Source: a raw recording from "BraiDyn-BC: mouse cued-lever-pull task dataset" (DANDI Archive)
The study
Water-restricted, head-fixed mice learn over 15 sessions to pull a lever with the right forelimb within 1 s of a tone and hold it for a water drop, during wide-field imaging of the dorsal cortex. The collection (25 mice) was made to relate cortex-wide activity to movement and learning.

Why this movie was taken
One unselected excerpt from training day 6 (47 of 96 trials rewarded). Left: blue-excited GCaMP6s fluorescence from excitatory neurons through the intact skull, fixed contrast. Right: blue minus violet dF/F, brighter = more active, -8.4% to +31.3%, against each pixel's 25th percentile in the clip. Signals are population activity, not single cells; some blood-flow signal may remain on vessels. Olfactory bulbs top, visual cortex bottom, left hemisphere left. 199 frames, 0-59.4 s, 0.3 s each (9 raw frames averaged), so faster changes are blurred. Scale not recorded. Tones: 3.9 s (missed) and 38.1 s (successful pull; water 38.3 s). Lever pulls, most without a tone, include 5.4-6.0, 9.1-9.9, 14.5-15.3, 17.5-18.5, 23.8-24.5, 27.8-28.4, 31.3-32.5, 38.2-50.6, 53.6-54.1 and 56.6-57.3 s. Licks accompany most pulls, with a long bout at 37.7-51.5 s. Body movement was also measured.

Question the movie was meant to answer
Does cortical activity change around tones, pulls, licks, water or body movement, and if so where, when and how alike in the two hemispheres?

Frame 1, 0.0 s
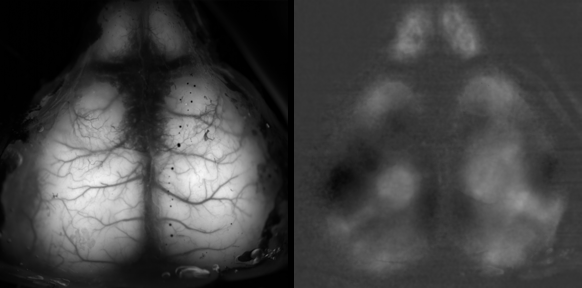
Excitatory (VGluT1-lineage) neurons across the mouse dorsal cortex express GCaMP6s, which brightens when spiking raises their calcium. The raw view shows both hemispheres through the skull, crossed by surface vessels that absorb light, with the olfactory bulbs in front. Frontal motor areas normally help plan and drive forelimb and tongue movements, somatosensory areas receive touch and body-position signals, and visual and retrosplenial areas lie behind. Callosal connections and shared brain-state inputs tend to keep the hemispheres in step. The experiment asks how this network responds when a partly trained mouse hears a tone, pulls with its right forelimb, licks and receives water; the right forelimb should engage left sensorimotor cortex most directly.

No tone or listed pull has occurred yet, but the cortex is not silent. Both olfactory bulbs and both anterolateral frontal areas are moderately active, while medial posterior cortex, probably retrosplenial, is low. Parietal activity is asymmetric: a compact patch on the left, probably trunk or hindlimb somatosensory or adjoining parietal cortex, faces a broader active region on the right that continues posterolaterally. Left lateral cortex, probably barrel-field somatosensory, is markedly low. Spontaneous activity, whisking or small body movements could produce this pattern; one frame cannot separate them.

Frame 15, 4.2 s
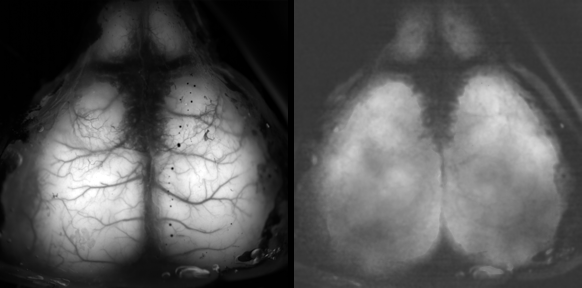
Excitatory neurons across both hemispheres have moved into a broadly active state, but the rise began before the tone. The patchy pattern at the start gave way to a brief widespread increase by 0.6 s, then to a low point near 2.1 s with only frontal cortex modestly active. By 3.6 s, before the 3.9 s tone, frontal motor and lateral, probably orofacial or whisker, areas were already climbing on both sides. By 4.2 s parietal, medial (probably retrosplenial) and, more weakly, posterior cortex had joined them, while the olfactory bulbs were slightly weaker than at the start.

No lick was recorded before 4.0 s and the load sensor was low (0.2 of the session average), so the early rise suggests arousal, whisking or preparation for licking more than gross body movement. Licking starts at 4.0 s, just after the tone, so the later spread into limb and medial cortex could come from the tone, the licks or both. No pull has occurred, so frontal activation here did not produce a timely pull. The close bilateral match fits shared state input and callosal coupling better than a right-forelimb command; a compact left parietal patch is the main asymmetry.

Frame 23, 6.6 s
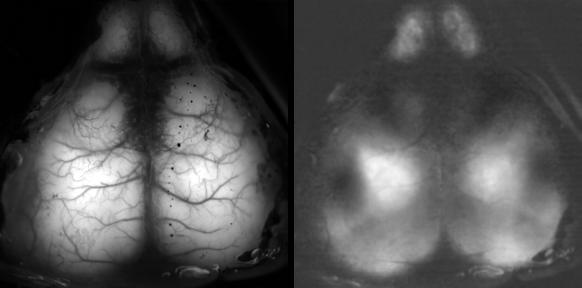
Activity has shifted from a cortex-wide state to paired parietal-somatosensory foci, probably hindlimb and trunk cortex with some forelimb territory. The left patch was growing by 4.5 s and both sides were strong by 5.1 s, after a lick bout (4.0-5.1 s) and around a very brief lever contact at 5.1 s, before the longer pull at 5.4 s. This fits licking, postural and limb movement leading up to the pull better than feedback from the pull alone. At first forelimb-side cortex was stronger on the right; as the pull began, the left rose while the right fell, and the left stayed stronger. That switch suits a right-forelimb action, but the large right response points to whole-body or bilateral sensory drive.

Frontal motor cortex was already declining at 4.5 s and fell sharply on both sides after the pull ended at 6.0 s. The foci outlasted the pull, partly because GCaMP6s decays slowly; the blood correction roughly doubles their apparent size by 6.0 s. Lateral, probably barrel, cortex became low, first on the left. The olfactory bulbs peaked near 6.0 s, perhaps with sniffing, and posterior, probably visual, cortex brightened late on both sides.

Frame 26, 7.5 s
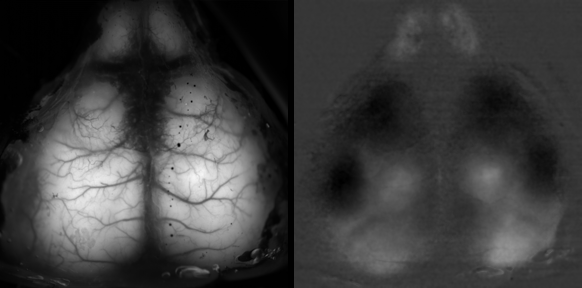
Cortical excitatory drive is subsiding after the pull, with no new listed pull or lick in this interval. The paired parietal-somatosensory foci shrink steadily, and the left loses its anterolateral extension and most of its strength by 7.2 s, at a pace compatible with GCaMP6s decay after spiking falls. The right focus fades more slowly and is now the stronger, so the left bias was confined to the time around the pull. Ongoing postural or left-body input could sustain the right side.

Frontal motor cortex drops below its low-activity reference on both sides, most clearly from 7.2 s, while lateral, probably barrel, cortex deepens on the left and then the right. This probably reflects withdrawal of movement or arousal drive, possibly with inhibition. The blood correction exaggerates the contrast, raising the limb foci and deepening the frontal low, but raw fluorescence falls below reference frontally too, so the decline is not only vascular. The olfactory bulbs weaken, while posterior, probably visual, cortex fades less, especially on the right, so the regions do not quiet together.

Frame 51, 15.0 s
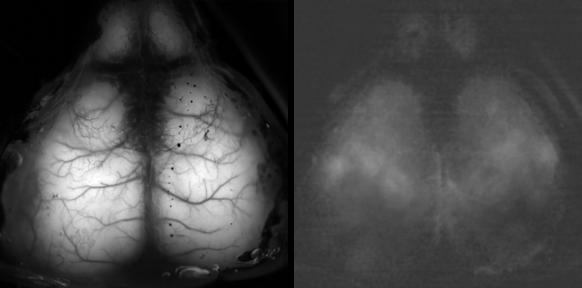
Excitatory neurons pass through three pull-related activations, the middle one small. At 8.7 s, before the 9.1 s pull, limb sensorimotor cortex was low, especially on the right. By the pull's end at 9.9 s, it was strongly active on both sides, with a sharper anterolateral focus on the left, probably forelimb cortex. This suits right-forelimb command or feedback, but the right side started lower and rose almost as much, so part of the left excess predates the pull, and the large right response again suggests whole-body drive. The foci had faded by 11.1 s. A short pull with licking at 11.4-11.8 s then lifted limb and lateral cortex weakly on both sides (to 5-9% at 11.7 s), and both hemispheres were low by 12.6 s, probably with reduced arousal or movement.

At 13.8 s, before the next pull, medial frontal, probably secondary motor, cortex rose while limb cortex stayed low, and the frontal rise strengthened by 14.4 s. This could be preparation or arousal, but 8.7 s showed no such clear rise. During the pull, at 15.0 s, with licking, activity is broader and weaker than at 9.9 s, including lateral, probably whisker or orofacial, areas. Pulls therefore do not evoke one fixed pattern.

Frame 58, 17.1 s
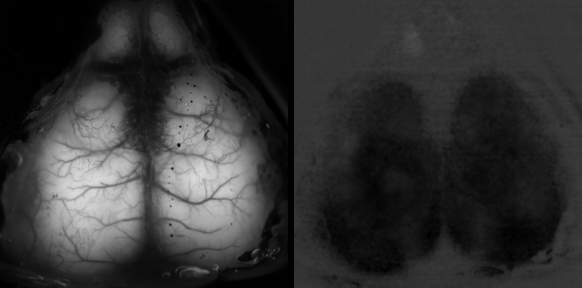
Excitatory cortex goes from a focused somatosensory response into a deep low across both hemispheres. The first pull ends at 15.3 s, but the mouse keeps licking and pulls again briefly at 15.8-16.1 s; limb and trunk foci sharpen over this time, compact on the left and broader on the right, with lateral, probably orofacial, and anterolateral frontal cortex re-brightening at 15.9 s. Medial frontal cortex fades meanwhile, a low gap, probably barrel cortex, opens first on the left, and the olfactory bulbs brighten, perhaps with sniffing. Because this overlaps the second pull and the licks, movement, command and sensory feedback cannot be separated here.

The collapse starts in posterior, probably visual, cortex at about 16.2 s, as that pull and the licking end, and takes in nearly everything by 17.1 s, leaving only a faint left parietal trace. Its extent suggests loss of a shared arousal or movement drive, with GCaMP6s decay. Raw fluorescence falls about as far as the corrected signal, so little of the low is created by the blood correction, although the left parietal trace is. At 17.1 s, 0.4 s before the next pull, no frontal ramp is visible, so the medial frontal rise before the last pull is not a consistent precursor.

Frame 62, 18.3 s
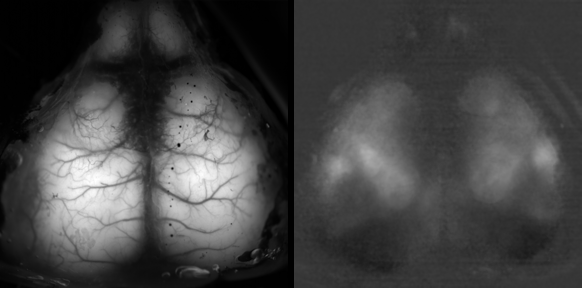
Excitatory sensorimotor cortex rebounds from the deep low as the mouse pulls the lever and licks (17.5-18.5 s). The left parietal limb/trunk patch strengthens first, at 17.4 s. Because each frame averages 0.3 s, this lead over the 17.5 s pull could be posture, early limb movement or the pull itself. By 17.7 s both hemispheres rise together, with a midline, probably retrosplenial, increase that then levels off while limb cortex outgrows it, perhaps an arousal or movement-onset signal or partly midline vessels.

Limb and frontal motor cortex then keep climbing. The left band's peak moves from its posteromedial end toward its anterolateral end, probably from hindlimb/trunk to forelimb cortex, and reaches about 17% against 8% on the right, after both started equally low. This left bias is the clearest so far and fits right-forelimb command or feedback. Compact lateral foci, stronger on the right, probably mark orofacial input from the recorded licks. Posterior, probably visual, cortex stays low, so this is selective sensorimotor recruitment rather than the cortex-wide activation seen at 4.2 s.

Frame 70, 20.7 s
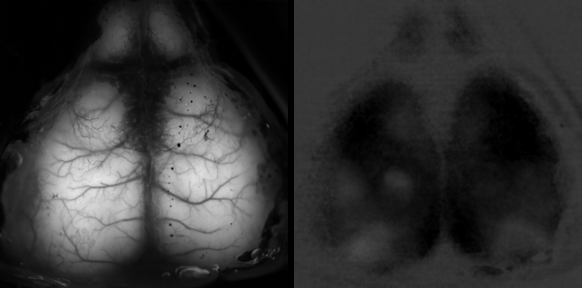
Excitatory cortex repeats the post-pull sequence: a sensory-weighted response, then a bilateral collapse. Left limb cortex is still strongest at 18.6 s, just after the pull and licking end. By 19.2 s frontal motor cortex and the lateral, probably orofacial, foci have faded, while the right limb/trunk area overtakes the left, close to a very brief lever contact at 19.1 s. The left bias is again brief, which fits a right-forelimb action followed by bilateral postural or sensory input; the load sensor is raised over 18-20 s (1.1 of the session average). A low gap, probably barrel cortex, opens first on the left and then the right, and the olfactory bulbs brighten until about 19.5 s, perhaps with sniffing.

Between 19.8 and 20.4 s nearly everything falls, and frontal cortex deepens further by 20.7 s. Unlike the 17.1 s low, this one spares posterior, probably visual, cortex, so it need not start there. Loss of shared arousal or movement drive is likely; raw fluorescence falls equally, so the blood correction does not create the low. The compact left parietal patch persists again, in raw fluorescence too, perhaps from local input.

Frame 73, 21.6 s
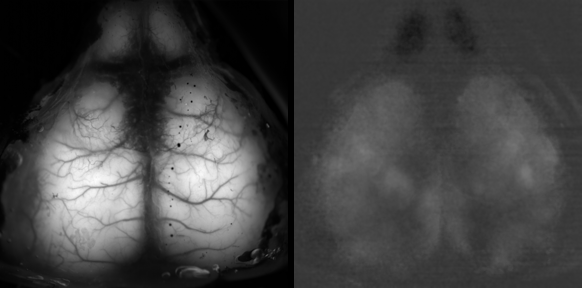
Excitatory neurons across both hemispheres leave the post-pull low and return to a moderate, widespread active state as the mouse makes another short pull with licking (21.3-21.7 s). Recovery begins frontally: by 21.0 s, just before the pull, anterior frontal cortex is lifting from its floor while more lateral sensorimotor cortex is still deeply low, especially on the right. By 21.3 s frontal motor cortex is above reference on both sides. Lateral, probably whisker or orofacial, areas and forelimb cortex join, and by 21.6 s midline retrosplenial cortex is also up and the right has a compact lateral focus.

This resembles a weaker version of the 4.2 s state, and like that one it includes licking. The order fits preparation or arousal followed by movement and feedback, although frontal cortex is only returning to reference before the pull. Forelimb cortex reaches similar levels on both sides (7-8%), so right-forelimb use leaves no left bias here. The olfactory bulbs instead stay darkened, so the drive is not uniform. The left parietal patch persists, now less distinct as its surroundings recover. Raw fluorescence rises slightly more than the corrected signal, so the rebound is not a product of the blood correction.

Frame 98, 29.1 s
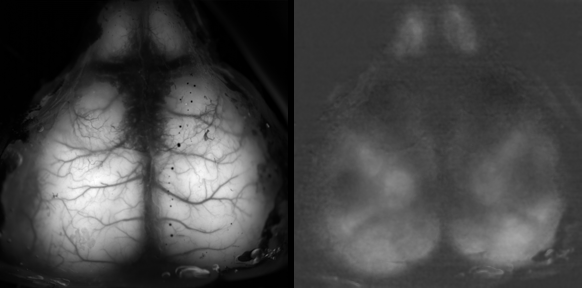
Excitatory cortex runs through two more pull cycles: low beforehand, a frontal rise around pull onset, then a posterior sensory phase. Both hemispheres are deeply low at 22.8 and 26.7 s, about 1 s before each pull. Frontal cortex then climbs from 23.4 s, before the 23.8 s pull, with midline, probably retrosplenial, cortex joining by 23.7 s and limb cortex still low; before the 27.8 s pull no such ramp appears. At 24.0 and 27.9 s, just into the pulls, frontal and midline cortex rise bilaterally, more weakly the second time. Vessel-shaped bright lines near the midline appear without measurable brain shift, so blood signal probably contributes to these midline onsets.

At 28.2 s left forelimb cortex is sharply stronger than the right (16% against 9%), as expected for a right-forelimb pull. At 25.2 and 29.1 s, both 0.7 s after release, frontal cortex has faded while limb/trunk foci and the olfactory bulbs are active, supporting postural or sensory input and perhaps sniffing. The right limb focus is stronger at 25.2 s, the left at 29.1 s. The second response has weaker limb but stronger posterior, probably visual, activity by then. At 26.7 s a compact left lateral patch, probably barrel cortex, stands out, perhaps from whisker input.

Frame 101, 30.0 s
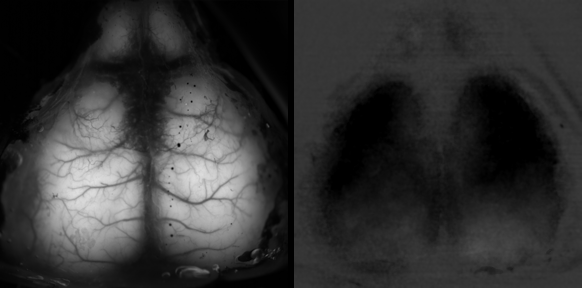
Excitatory cortex drops from the post-pull sensory phase into another deep bilateral low, with no listed pull in this interval. The decline runs roughly front to back: frontal motor cortex falls further on both sides at 29.4 s as the limb/trunk foci fade, then lateral sensorimotor cortex follows by 29.7 s. Posterior, probably visual, cortex holds longest, especially on the right, and is still near reference at 30.0 s. The 17.1 s collapse started posteriorly, so these lows share an end state but not a fixed route.

The near symmetry suggests withdrawal of a shared arousal or movement drive, while visual input or local activity may sustain posterior cortex. The olfactory bulbs fade too, perhaps as sniffing slows. Frontal and lateral areas reach the display floor within about 0.6 s, and raw fluorescence falls with them, so blood signal explains little of the anterior low; posteriorly, the correction does prop up the last part of the hold. The left parietal patch almost disappears this time, so its persistence through earlier lows is not a fixed feature.

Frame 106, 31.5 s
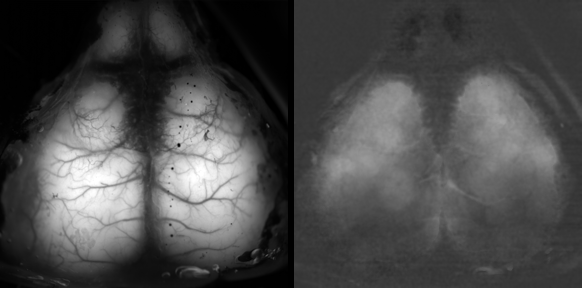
Excitatory frontal motor cortex now switches on well before the pull, and activity then spreads back into sensorimotor cortex. The low first reaches even posterior, probably visual, cortex at 30.3 s. By 30.6 s, about 0.7 s before the 31.3 s pull and the licks that start with it, paired frontal regions have rebounded while limb/trunk cortex stays low, most deeply on the right. Frontal activity strengthens by 30.9 s and extends posterolaterally on both sides, probably into orofacial or whisker areas. Hindlimb/trunk cortex fills in clearly only by 31.5 s, just into the pull, although raw fluorescence there is already rising from 30.9 s, so the blood correction lengthens the apparent lag.

This order fits preparation or early movement before sensory feedback, but the near symmetry fits arousal or whisking drive too. The frontal lead is larger and earlier than the small ramp at 23.4 s, and the 27.8 s pull had none, so lead time varies between pulls. The olfactory bulbs darken as frontal cortex rises, then partly recover. The midline increase at 31.5 s again includes vessel-shaped lines, so its retrosplenial component is uncertain.

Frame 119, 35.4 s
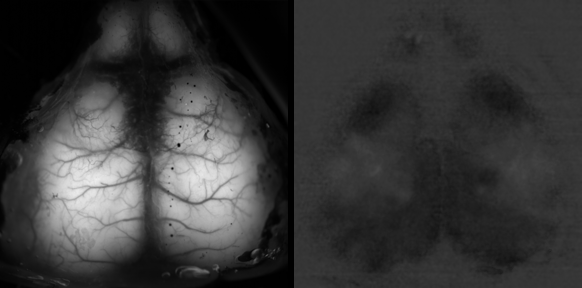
Excitatory cortex completes the pull cycle, then produces a second, weaker limb activation around brief lever contacts (33.8 and 34.2 s) and licking (34.1-34.5 s). During the long pull, at 32.1 s, activity concentrates in oblique limb bands on both sides, probably hindlimb/trunk to forelimb cortex, while frontal cortex remains active. At 32.7 s, just after release, the bands stay strong, frontal cortex fades, low gaps (probably barrel cortex) stay dim between brighter neighbours, and the olfactory bulbs brighten. The bands are nearly symmetric, so a clear left bias does not accompany every right-forelimb pull.

Posterior, probably visual, cortex peaks late, at 33.0 s, about 0.5 s after release. By 33.6 s frontal cortex is below reference and posterior activity has mostly drained away. Limb and orofacial cortex then rebound at 34.2 s and strengthen by 34.8 s, with weak frontal and little bulb activity; licking and small forelimb movements on the lever are the likely drivers. Vessel-shaped lines return at 34.2 s without measurable brain shift, so blood signal may accompany such onsets. By 35.4 s both hemispheres are low again, including posterior cortex, with only faint limb traces.

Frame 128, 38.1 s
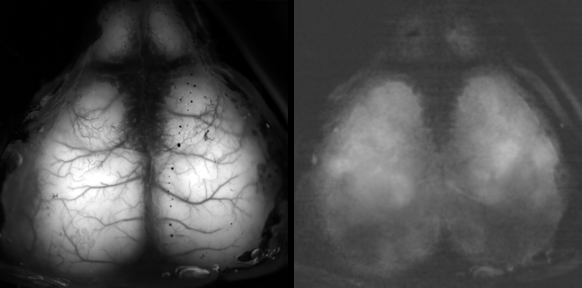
Excitatory frontal cortex switches on about 1.8 s before the tone, so the tone did not trigger this activation. From a deep bilateral low at 36.0 s, paired medial frontal, probably secondary motor, regions rise at 36.3 s. Lateral foci, probably barrel cortex, join by 36.6 s, clearer on the left, and both strengthen by 37.2 s. Limb cortex stays low in the corrected signal, most sharply on the right, but its raw fluorescence is slightly raised, so the blood correction makes the limb area look more silent than it probably is. The load sensor is low over 36-38 s (0.2 of the session average) and no lick precedes 37.7 s, which fits whisking or arousal with a still body, perhaps anticipation, though a frontal rise also preceded the missed tone.

By 37.8 s, around the start of licking at 37.7 s, activity spreads across both hemispheres, consistent with orofacial movement and shared arousal; vessel-shaped lines signal some blood contribution. At 38.1 s limb cortex fills in on both sides, brightest in a right lateral focus, and the olfactory bulbs recover. Averaging may mix tone, pull and even water onset here, but no left bias marks the right-forelimb pull.

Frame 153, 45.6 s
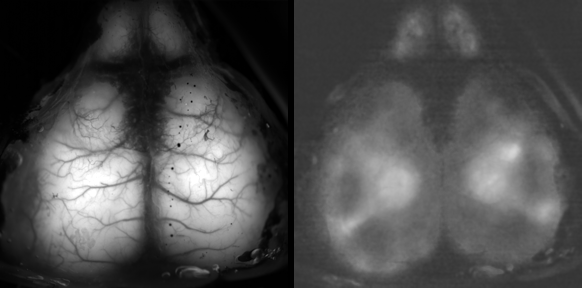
Excitatory cortex moves from the broad activation around the tone into a prolonged, mostly somatosensory state while the lever stays pulled and licking continues after water. By 39.3 s oblique limb bands, from hindlimb/trunk to forelimb cortex, are strong on both sides with anterolateral frontal and lateral, probably orofacial, activity, while the posterior part of medial frontal cortex has faded. This fits limb and tongue movement with sensory feedback; reward may contribute, but cannot be separated from licking.

At 40.5-42.0 s, when the load sensor shows the strongest body movement of the recording (2.8 times the session average over 40-42 s), the left band contracts to its hindlimb/trunk end while the orofacial foci stay bright, so postural or hindlimb input is a likely driver. Left forelimb cortex rebounds to match the right at 42.9 s, then limb activity drops, most on the left, to a dip at 44.4 s, and recovers by 45.6 s; holding the lever does not produce a steady left forelimb signal. The compact right forelimb focus is now stronger, perhaps from left-paw movement or contact. Frontal and orofacial activity has weakened despite continued licking. Narrow strips behind the low, probably barrel, areas and bright olfactory bulbs suggest added sensory input, perhaps whisking and sniffing.

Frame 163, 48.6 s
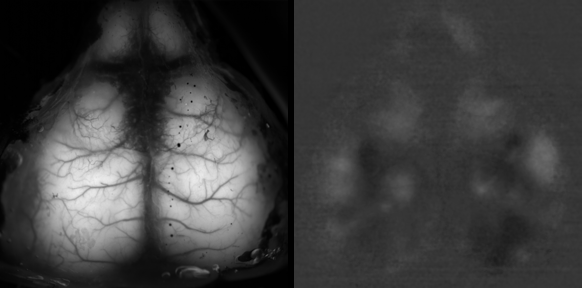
Excitatory cortex leaves the somatosensory state and ends in a frontal-lateral pattern, although the lever stays pulled and licking continues. At first, posterior, probably visual, cortex brightens on both sides, slightly more on the left, by 46.2 s. The left limb band also sharpens while the right forelimb focus weakens. By 47.1 s posterior and midline cortex have dropped quickly. Limb/trunk foci outlast them, fading gradually to small remnants by 48.6 s, which probably reflects reduced limb or postural input; the body is not simply still, however, as the load sensor stays near the session average (1.2, then 1.0).

Paired frontal motor areas, and lateral areas that are stronger on the right, then stand out. The right lateral response expands into the former low gap, probably barrel cortex, which suggests renewed whisker input, with orofacial movement also possible. This recalls the pattern at 36.6-37.2 s, before the tone, but here the mouse is licking and moving more, so the pattern is specific neither to pull preparation nor to a still body. Neither holding nor licking alone fixes the cortical state; arousal, whisking or posture probably adds to it.

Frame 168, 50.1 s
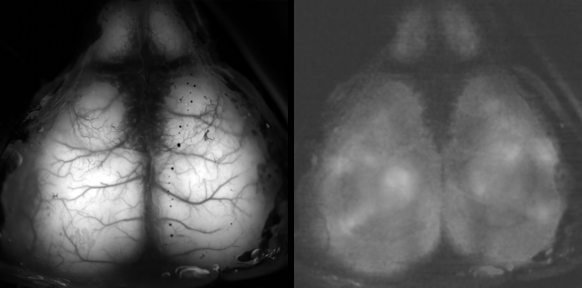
Excitatory cortex moves from the frontal-lateral pattern through a limb-weighted phase into cortex-wide activation, all while the lever is held and licking continues. At 48.9 s paired midline, probably retrosplenial, areas rise briefly as the lateral foci shrink. Hindlimb/trunk foci then strengthen on both sides, and by 49.5 s the left is larger and brighter. A strip reappears behind the left low gap, probably barrel cortex. This suggests renewed postural or limb input; the left bias sits in hindlimb/trunk rather than clearly forelimb cortex, so it need not reflect the right-forelimb hold.

From 49.8 s, and steeply by 50.1 s, nearly all cortex and both olfactory bulbs rise together, including posterior, probably visual, areas. Raw fluorescence brightens by about the same amount, so the jump is calcium rather than blood correction. The near-symmetric jump, about 0.5 s before lever release, fits shared arousal or whole-body movement, perhaps preparing the release. The brain shows no measurable sideways shift at this moment; the faint glow outside the cortex follows cortical brightness and is probably scattered light.

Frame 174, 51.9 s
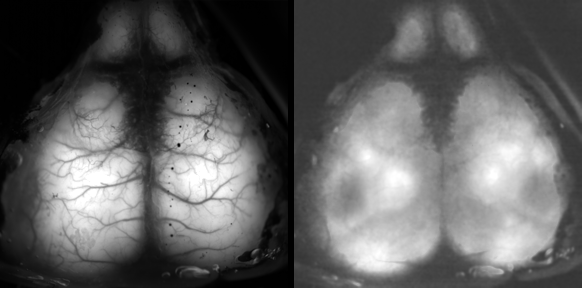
Excitatory neurons across both hemispheres keep building activity through lever release at 50.6 s, a second short pull at 51.2-51.5 s and the last licks at about 51.5 s, so the jump at 50.1 s was the start of a sustained state. The load sensor is high over 50-52 s (2.2 times the session average), so whole-body movement is the best-supported driver. Preparing the release cannot explain a rise that continues afterwards, but the renewed pull, licking, arousal and slow GCaMP6s accumulation can all add to it.

The strongest drive is somatosensory. The left hindlimb/trunk focus leads at 50.4 s, and a left anterolateral focus, probably forelimb, sharpens by 50.7 s. The right limb band strengthens from its forelimb end by 51.0 s, and its hindlimb/trunk end catches up by 51.9 s. The blood correction supplies up to a third of the limb foci by then, but raw fluorescence is strongly raised too. Posterior, probably visual, cortex also brightens, at first more on the left, and the olfactory bulbs strengthen, perhaps with sniffing. Frontal cortex rises moderately instead of fading as after earlier pulls. The low gaps, probably barrel cortex, stay weakest, so recruitment remains selective.

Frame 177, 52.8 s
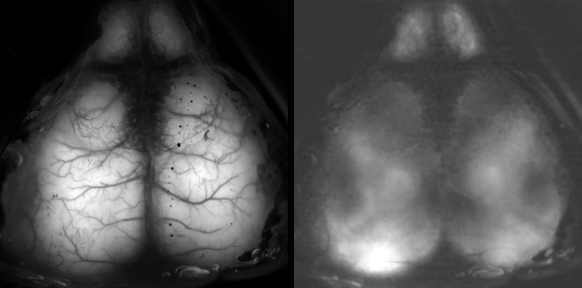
Excitatory cortex leaves the sustained active state from front to back, with no listed pull or lick in this interval. The limb foci hold through 52.2 s, the right one broadening along its forelimb-hindlimb axis, while frontal motor cortex is already slipping. Decline is modest to 52.5 s, then steep by 52.8 s across frontal, limb and medial, probably retrosplenial, cortex on both sides, by similar amounts left and right. This bilateral drop suggests that a shared movement or arousal drive ended. Its pace, forelimb cortex falling from about 25% to 14% in 0.3 s, is still within reach of GCaMP6s decay after spiking stops (half-decay about 0.4-0.65 s in other transgenic mice [PMC4177405]), because the signal was falling toward a level below reference. Raw fluorescence falls together with the corrected signal.

Posterior, probably visual, cortex holds on instead, most strongly on the left, in raw fluorescence too, and the olfactory bulbs stay bright, perhaps with continued sniffing. Local visual or internally generated activity could sustain the left focus, though its place beside the cortical edge leaves some vascular contribution possible. At 0.8 s before the next pull, frontal cortex shows no ramp.

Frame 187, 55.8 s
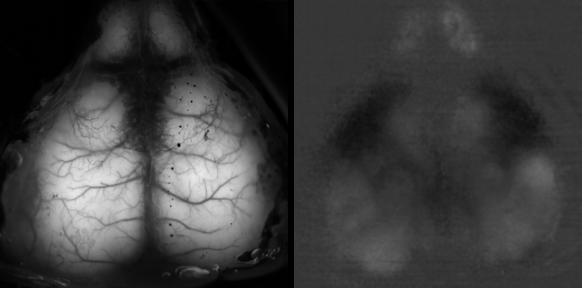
Excitatory cortex runs through another pull cycle and ends in a selective low. At 53.4 s, 0.2 s before the pull, both hemispheres are weak except for lingering posterior activity, with medial frontal areas slightly below reference, so this pull has no visible frontal ramp. Activity rises bilaterally at 53.7 s, just into the pull and the licks that start with it, with a vessel-shaped line indicating some blood signal. By 54.3 s, just after release, limb bands and frontal cortex are strong on both sides; the left anterolateral spot is sharp, probably forelimb, but there is no clear overall left bias.

Frontal cortex fades first, while limb, posterior (probably visual) and bulb activity persists to about 55.2 s. Licking continues to 54.7 s and the lever is touched again at 54.9 s, so this sensory-weighted phase partly reflects ongoing movement, and the load sensor is high over 54-56 s (1.7). A right lateral focus, probably orofacial or barrel cortex, peaks at 54.9 s and outlasts its neighbours. By 55.8 s anterolateral cortex, probably orofacial and forelimb sensorimotor, is deeply low, yet medial frontal cortex stays near reference and the lateral areas, brightest on the right, have not yet emptied. Lingering whisker or facial input could explain this uneven withdrawal.

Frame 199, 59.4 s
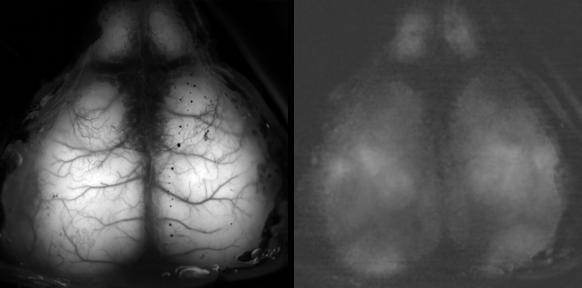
Excitatory cortex runs through two more pulls, a longer one at 56.6-57.3 s and a short one at 58.9-59.3 s, both with licking. At 56.4 s, 0.2 s before the first, lateral sensorimotor cortex is deeply low on both sides and frontal cortex shows no ramp, although a narrow midline band and posterior cortex are slightly raised. The relative sparing of barrel areas at 55.8 s was brief. During the pull, at 57.0 s, nearly all cortex rises together without left bias, fitting shared arousal or whole-body movement. By 57.6 s, after release, frontal cortex has faded while posterior, probably visual, cortex and right forelimb and lateral areas remain active, again a sensory-weighted phase. At 58.2 s most cortex collapses, sparing posterior areas; raw fluorescence falls as far, so this is not blood correction.

Medial frontal cortex recovers first, by 58.8 s, around the start of the second pull, with a left lateral, probably barrel, patch. By 59.4 s limb bands, lateral areas and olfactory bulbs are active bilaterally, as expected from the pull and licks. Across the clip, then, pulls and licks coincide with largely bilateral activation, frontal cortex sometimes rises ahead of them, and left forelimb bias is occasional.

